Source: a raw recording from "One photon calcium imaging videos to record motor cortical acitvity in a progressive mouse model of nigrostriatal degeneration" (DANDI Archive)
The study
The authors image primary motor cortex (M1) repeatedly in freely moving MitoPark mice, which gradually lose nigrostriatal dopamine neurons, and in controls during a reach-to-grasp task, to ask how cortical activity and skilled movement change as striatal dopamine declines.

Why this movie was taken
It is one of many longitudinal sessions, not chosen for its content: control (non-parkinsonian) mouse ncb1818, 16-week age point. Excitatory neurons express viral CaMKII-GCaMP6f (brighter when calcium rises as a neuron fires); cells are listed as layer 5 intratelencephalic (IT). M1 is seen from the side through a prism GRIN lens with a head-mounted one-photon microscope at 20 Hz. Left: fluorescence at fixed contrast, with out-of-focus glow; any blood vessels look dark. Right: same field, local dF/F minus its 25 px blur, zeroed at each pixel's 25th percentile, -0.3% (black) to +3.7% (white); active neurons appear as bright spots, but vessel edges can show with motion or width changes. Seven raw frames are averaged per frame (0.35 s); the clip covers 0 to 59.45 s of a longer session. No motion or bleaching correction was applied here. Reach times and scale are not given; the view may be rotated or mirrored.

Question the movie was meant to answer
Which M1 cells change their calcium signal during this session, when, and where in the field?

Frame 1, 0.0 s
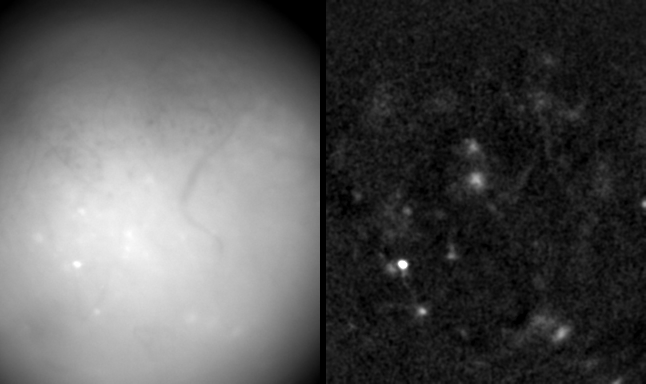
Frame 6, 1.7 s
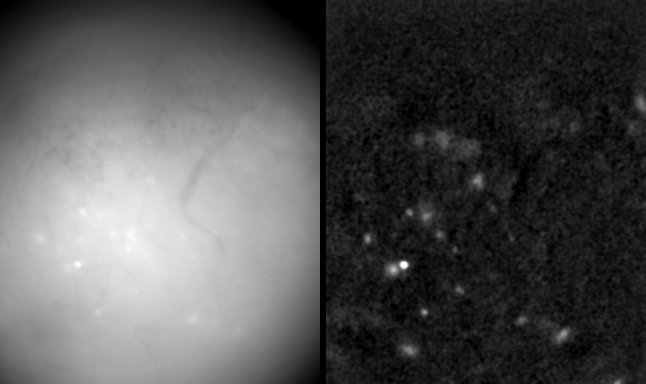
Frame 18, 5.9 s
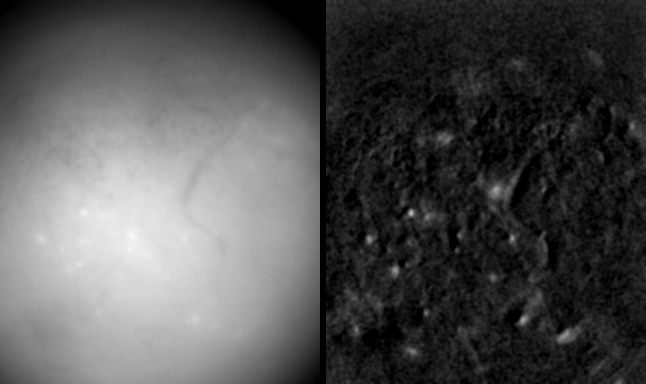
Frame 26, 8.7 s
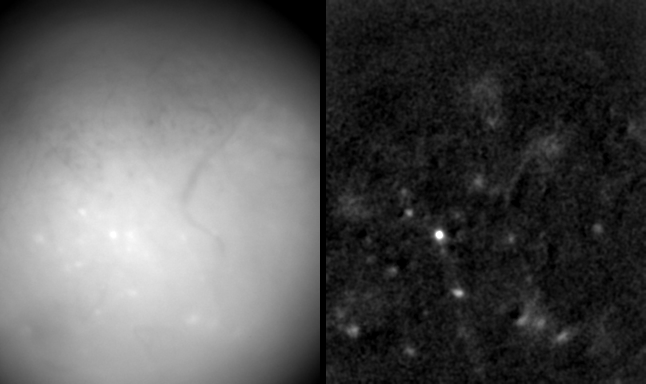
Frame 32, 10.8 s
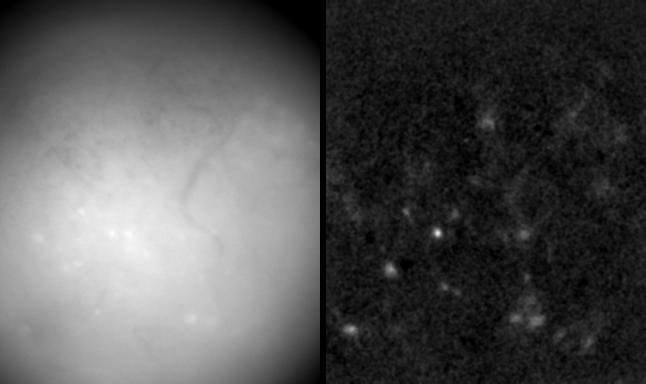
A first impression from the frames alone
Two sets of neurons appear to trade places for tens of seconds, and the first set comes back. Frames: matching positions across notes suggests several differently named sources are the same cells. The far-left soma is raised at about 1.4-6.6 s, is not evident through the middle of the clip, and returns from about 37 s to the end. The soft neighbour is raised at 0-15 s and 46-59 s. The small upper-left cell is raised to about 13 s and from about 38 s. In between, the soma beside the column (about 17-34 s) and the compact soma below the bend (about 17-38 s) fire repeatedly, yet show no clear bouts outside that window. Individual bouts last seconds, but membership seems to hold for 15-20 s. Inference: an ensemble or state switch slower than single bouts, perhaps tied to behaviour such as waiting, reaching or eating. The lower-left soma joins in both periods, so the split is not complete. One cycle in one minute could be chance, and a slow focus change could favour different depths.

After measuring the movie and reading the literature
Two-group neuron switch not distinguished from chance
In one minute of recording, three motor-cortex cells are brighter early and late while two others fire mainly in between, but the three do not switch together and a split at least this neat turned up in all 140 time-shuffled versions of the same 54 traces, so it cannot be told from chance.

The tests that would decide this, whether the same sets alternate again and whether switches follow reaching, cannot be run: the clip is 59 s of a roughly 20-minute session and has no behaviour times.

Single cells behave largely as described. With motion and local background corrected, the soft and upper-left cells are raised early and late, and the column and bend cells fire almost only from about 17 to 38 s, peaking at 5.5 and 7.6%. The far-left soma fits less well: it is nearly off by about 10 s and has a bump inside the window.

The first set does not act as a group. Its three cells fade and return at different times and none of its three pairs is unusually correlated against shifts. The lower-left soma follows the far-left soma yet fires in both phases.

The named split is not distinguishable from selection. All 140 shifted copies of the 54 traces contain a three-plus-two split at least as strong, as do 98% of 107 unshifted samples from other movies. Out-in-out and middle-only cells number 2 and 7 against 3.5 and 6.8 expected, and no 5 s pattern returns after 20 s or more. None of five other movies shows an excess.

Several results go the other way. At the strictest of five thresholds the joint count exceeds chance (p 0.015), and 16 of 1411 pairs reach the column-bend correlation where 6.2 are expected, so some cells do co-fire. The count of equally good splits is borderline (p 0.05), and planted three-plus-two sets are detected at most 27% of the time. The data argue against a large switch, not decisively against a five-cell one.

Image position also follows the split, and regressing it out lowers the contrast from 0.985 to 0.696. In-plane shift or mild blur is too small to make the main signals (at most 0.26%), though it could supply about a quarter of the upper-left cell's. Whether the displacement reflects posture is untested.

The seven-frame average cannot make 15-20 s plateaus; the short excerpt can make one cycle look meaningful. The source passages read report reach-aligned clusters, not slow alternation. Slow anticorrelated ensembles are known in cortical slices and prefrontal cortex.

Verdict: real single-cell traces and some real co-firing; the two-set returning switch is not supported (chance grouping about 0.7).

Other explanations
1) Real small two-set switch, with or without a behavioural cause: about 0.12. For: strict-threshold joint p 0.015, excess co-firing pairs, low power to reject. Against: staggered transitions, 0 of 3 first-set pairs linked, one cycle, lower-left crosses it. A behavioural cause is untested.

2) Slow focus or position change: about 0.1 as a main contributor. For: y displacement follows the split (-0.14, +0.17, -0.04 px) and correlates with upper-left -0.78, column +0.62, bend +0.56, also when measured on specks or the vessel only. Removing image shift (linear and squared) lowers the named contrast from 0.985 to 0.696 and column-bend r to 0.55. Static contrast dips to 0.987 in the middle, near the 0.982 of a 0.5 px blur, and correlates with upper-left +0.51, column -0.50, bend -0.43. Against: a 0.6 px shift gives at most 0.26% and a 0.5 px blur at most 0.18%, while column and bend reach 5.5 and 7.6% with repeated sharp onsets. For upper-left (1.0-1.3%) the modelled shift could supply about a quarter. Larger axial motion was not measured. Regression may also remove activity that truly accompanies movement.

3) Crosstalk from lower-left into soft, 12 px away: soft rises at about 12 s with lower-left off, level r -0.25. Minor; no CNMF-E was run.

4) Projection, averaging or excerpting. The 7-frame mean (0.35 s) cannot create 15-20 s plateaus. The right panel's 25th-percentile zero and clipping can exaggerate on/off contrast, but left-panel traces give the same order. One-photon side view mixes depths, so soft sources may be more than one cell. Excerpting matters most: 59 s of about 20 min can show one apparent cycle by chance. No repeated frames (minimum difference 3.9 grey levels).

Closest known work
Nearest opened: PMC5766587 (passages): two anti-correlated ensembles at several seconds in isolated mouse S1 slices, electrode arrays, 10-30 min, layer-separated. Same idea; differs in tissue, method, many fluctuations. Left as new here: nothing established.
PMC6458908 (opened, passages): in mouse medial prefrontal cortex, many neurons anticorrelate with the population on slow but not fast timescales, largely with arousal. Same timescale; differs in region, spikes, pupil, long recordings.
PMC13252005 (source; opened, passages): up- and down-modulated reach-aligned M1 clusters; not slow alternation.
PMC13331482 (opened, passages): intermingled response subpopulations in sensorimotor cortex during reach-to-grasp; trial-aligned layer 2/3.
PMC8376248 (not opened; abstract opening only): ensembles stable over weeks in visual cortex.

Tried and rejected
- First population test dropped sources correlated with image shift, including soft, upper-left and column; redone with 54 sources.
- First sharpness measure (-0.52 with soft) included active cells; replaced by static-structure projection with planted blur.
- My first draft called the column-bend pair genuine; the selection-aware pair count supports an excess of such pairs, not this one individually.
- Circular shifts wrap clip ends; checked with unwrapped cross-movie samples, which keep some within-movie pairs and may be faster traces.
- Not run: full-session alternation, reach alignment, CNMF-E, cell matching to 18 weeks (data absent or not attempted).

